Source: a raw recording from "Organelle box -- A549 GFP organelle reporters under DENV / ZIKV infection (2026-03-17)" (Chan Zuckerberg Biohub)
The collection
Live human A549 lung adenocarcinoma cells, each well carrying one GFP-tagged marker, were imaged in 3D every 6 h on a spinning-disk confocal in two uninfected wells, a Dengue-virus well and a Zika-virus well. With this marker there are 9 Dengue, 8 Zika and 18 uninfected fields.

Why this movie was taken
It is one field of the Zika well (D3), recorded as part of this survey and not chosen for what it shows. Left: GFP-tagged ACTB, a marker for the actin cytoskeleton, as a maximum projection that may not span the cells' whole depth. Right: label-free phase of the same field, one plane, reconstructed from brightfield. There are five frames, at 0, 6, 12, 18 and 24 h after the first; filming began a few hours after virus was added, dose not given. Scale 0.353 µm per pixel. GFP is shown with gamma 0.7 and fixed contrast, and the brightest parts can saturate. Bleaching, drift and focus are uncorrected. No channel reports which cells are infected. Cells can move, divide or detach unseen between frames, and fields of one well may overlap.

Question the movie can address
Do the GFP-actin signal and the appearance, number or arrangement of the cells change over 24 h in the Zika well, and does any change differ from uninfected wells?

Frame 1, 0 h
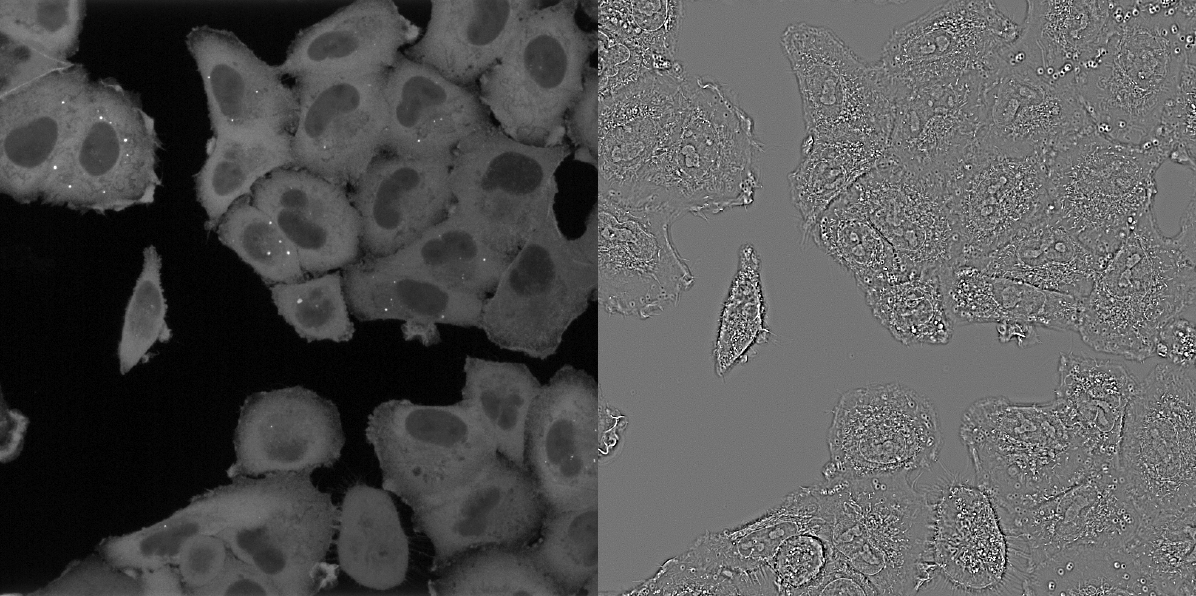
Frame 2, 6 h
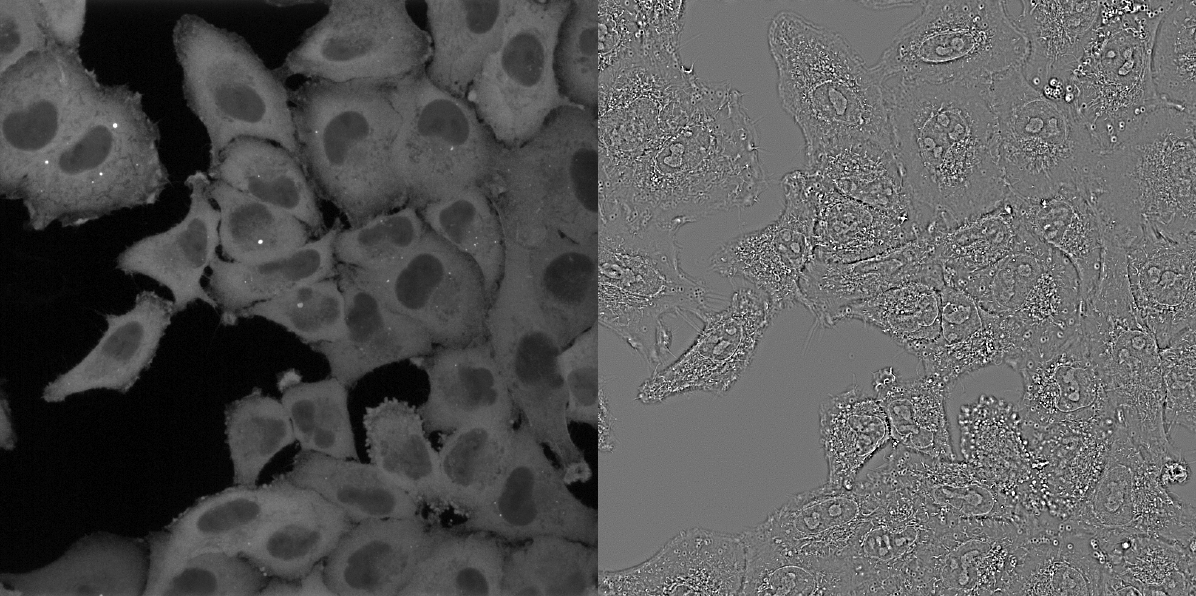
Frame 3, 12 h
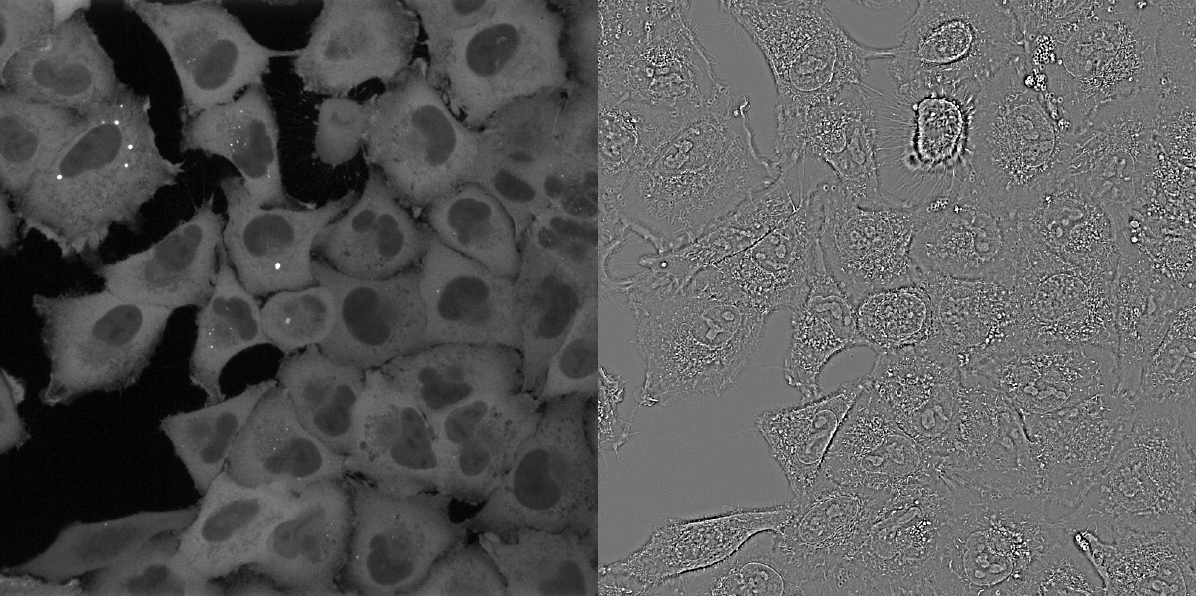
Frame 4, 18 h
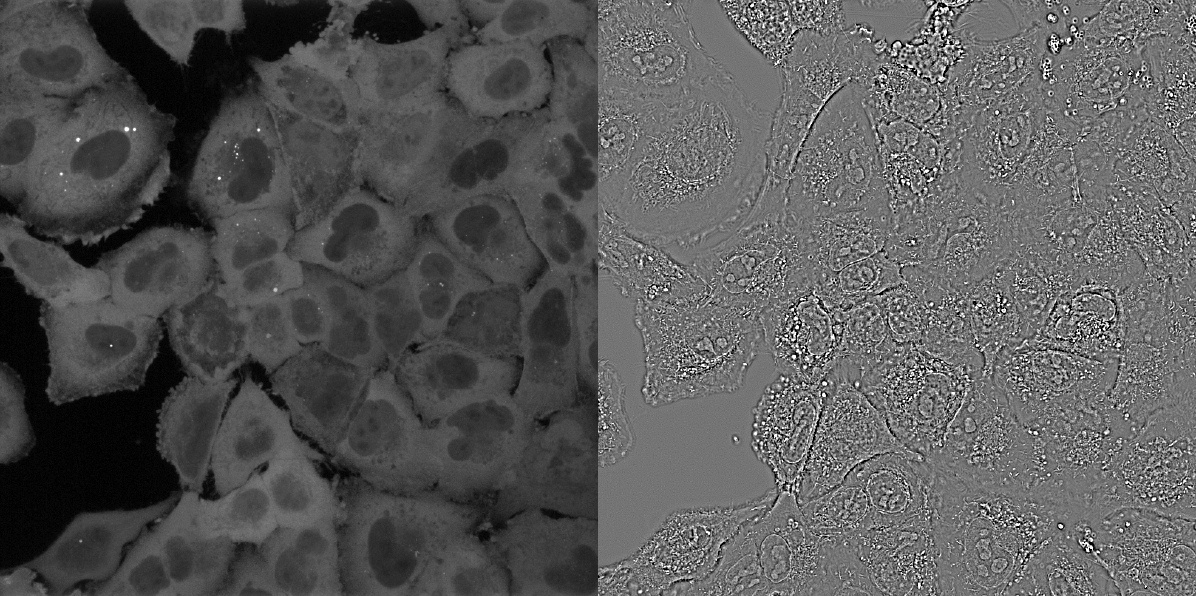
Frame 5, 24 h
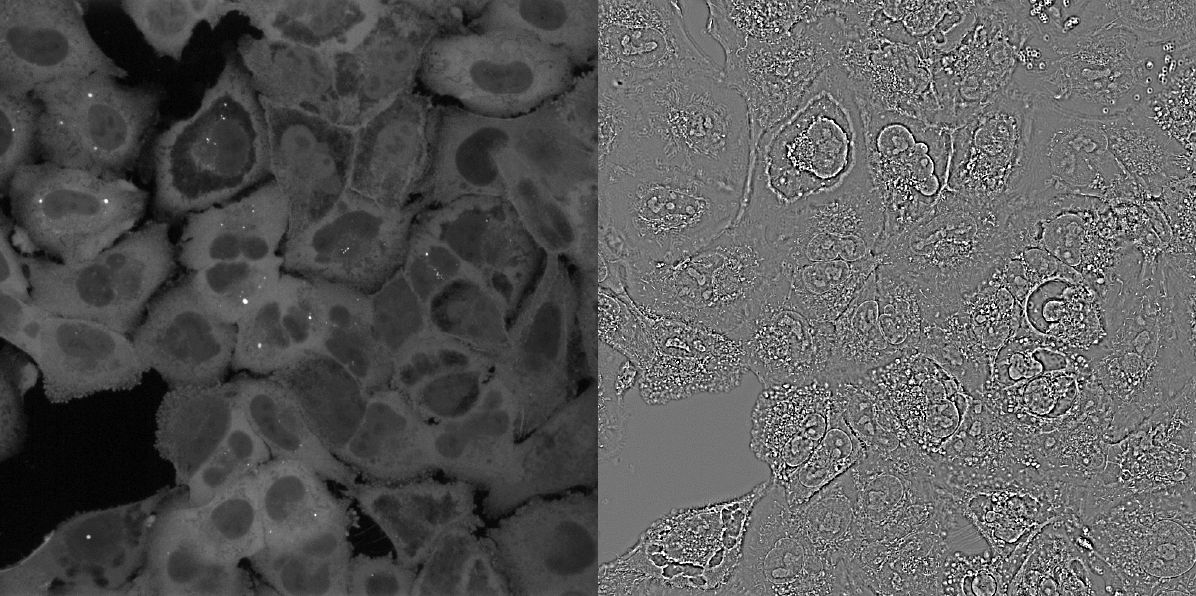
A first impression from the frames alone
Many cells cross into gross vacuolation within one 6 h interval while remaining spread. At 18 h one cell has a sharp perinuclear cleft and a few are granular or mottled. At 24 h at least eight have large vacuoles. The near-simultaneous appearance suggests a threshold step, such as vacuole fusion after hidden ER loading, and not a steady build-up. Cells keep their cortex and attachment, which fits a paraptosis-like process better than blebbing apoptosis. The comparison in the notes found no such vacuoles in three uninfected fields but did find them in another Zika and a Dengue field.

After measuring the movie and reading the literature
Infected lung cells fill with large vacuoles
In one Zika-treated field, eight attached lung cells showed large clear cavities 24 hours into filming where none was counted 6 hours earlier; this is a known kind of Zika damage, and six-hourly pictures cannot show whether it is a sudden switch.

First, what cannot be tested here: which cells are infected, whether the vacuoles are ER, whether the cells die, and whether there is a threshold. The files carry no viral, ER or death marker, and frames are 6 h apart.

Zika virus replicates on the endoplasmic reticulum, and in several cell types infection swells that compartment into large vacuoles. The first reader saw many cells here become grossly vacuolated between 18 and 24 h and proposed an abrupt step.

The vacuoles are real. At 24 h, smooth cavities with sharp edges surround or indent the nucleus and organelle mass in several cells. Most sampled cavities have about a third of the GFP of nearby cytoplasm, though nuclei are nearly as dark and one sampled point was brighter. Vacuolated cells remain spread and attached.

In shuffled phase tiles the main field gave 0 definite large-lumen cells at 6, 12 and 18 h and 8 at 24 h, leaving aside the one cleft at 18 h. ZIKV_8 and ZIKV_4 gave 3 each at 24 h, ZIKV_8 one already at 18 h, and the Dengue field 1 plus 3 foamy cells. Two uninfected fields gave none definite and one ambiguous pair. Blinding was weak, as I had seen many of the frames. Strong-edge phase at 24 h was 3.9-4.8 % of cell area in four infected fields and 1.4-1.9 % in two uninfected, but uninfected frames at other times reached 2.85 %. There is one well per virus, so a well effect is not excluded.

Suddenness is where the claim weakens. Of three cells tracked from 18 to 24 h, all enlarge their dark area; two had no obvious precursor and one had a clear cleft. Strong-edge phase in the main field had doubled by 18 h, partly from granular cells and debris. Small dark GFP spots rise by 18 h in two Zika fields but not in the third or in Dengue, and near the noise floor. Swelling over several hours, out of step between cells, explains this as well as a switch does.

Could the imaging make it? A maximum projection can hide a lumen but not create one, and a single phase plane can miss one, so earlier lumens may be undercounted. A focus change may add phase contrast at 24 h, but would not darken GFP in the same shapes.

The nearest opened account is a review describing ER-derived Zika vacuoles and paraptosis-like death; the primary paper could not be opened. One A549 paper reports blebbing apoptosis when RIG-I is missing. The record has no paper. I conclude: known vacuolation in another cell line, with the timing claim unproven.

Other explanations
1. Swelling over several hours, with lumens noticed once large. For: the cell with a cleft at 18 h becomes the crescent-lumen cell at 24 h; main strong-edge phase 1.61, 3.27, 4.80 % over 12, 18, 24 h; small GFP-dark spots per 10^4 px 43.8, 50.2, 55.6 in main and 41.9, 48.2, 53.3 in ZIKV_4, against 40.6-45.5 in controls. Against: ZIKV_8 (44.0, 43.8, 44.3) and DENV_1 (42.3, 43.5, 44.4) show no clear rise; the count sits on a noise floor near 42, and dimming GFP can raise it; 2 of 3 tracked cells had no obvious precursor. About 50 %, against about 20 % for a true switch; 30 % undecided.
2. Lumens already large but out of the phase plane at 18 h. Against: the GFP projection of 3 tracked cells shows no comparable lumens. But a maximum projection can hide a lumen under bright cytoplasm, and may not span the cell. About 10 %, not excluded.
3. Endosomal or macropinocytic vacuoles (methuosis-like). Not excluded without markers; reported in A549 with a drug (abstract). About 20-25 %.
4. Focus, display or imaging stress. For: fine phase contrast also rises in infected fields at 24 h (Laplacian SD 109-118 against 96-103 in uninfected), which a focus change could add to. Against: lumens agree in GFP; two uninfected fields imaged alike show none. About 3 %.
5. Rounded or dividing cells miscounted. These occur (tiles 10, 12, 37) and look different; the ambiguous uninfected2_5 pair is probably this.

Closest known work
Nearest opened: PMC6971992 (passages), a review. It says time-lapse and electron microscopy showed extensive ER-derived vacuoles in Zika-infected cells, ending in paraptosis-like death. Same phenotype. Differs: it has ER and death evidence, and the passages do not concern A549. Left as new here: only the cell line, with 6-hourly frames, and a similar look in one Dengue field.
Monel et al. 2017, EMBO J, PMC5470047: the primary report, tried but could not be opened; known here through citing papers, which name HeLa cells, fibroblasts and astrocytes.
PMC9555206 (opened at passages): Zika vacuoles in neural progenitors, increased at 72 h. Differs: cell type, later time, electron microscopy.
PMC7508361 (opened at passages): paraptosis-like vacuolation in Zika-infected myoblasts at 48 h. Differs: cell type and time.
PMC7349056 (opened at passages): A549 and Zika at low dose; RIG-I knockout cells show apoptosis with shrinkage and blebbing at day 4, wild type largely protected. Same cell line; no vacuoles in the passages read.
PMC9640912 (opened at passages): live single-cell ER expansion in Dengue infection; no vacuole passage returned.
PMC13288479 (abstract only): Zika and West Nile aggresomes in A549; perinuclear clustering, not large vacuoles.

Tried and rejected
Count of long strong phase edges: too noisy and raised by dividing cells (uninfected 6 and 7 in single frames). Small GFP-dark-spot density: weak trend above a noise floor, misses the vacuolation in ZIKV_8 and DENV_1, not used as proof. Fixed-point GFP sampling: one point missed its lumen and read as cortex; line profiles were used instead. First reader's refuters: uninfected fields do not show it (0 definite cells in two fields); out-of-plane lumens at 18 h are made unlikely but not excluded. Only 6 of 35 fields were opened, so the full blind count is undone.

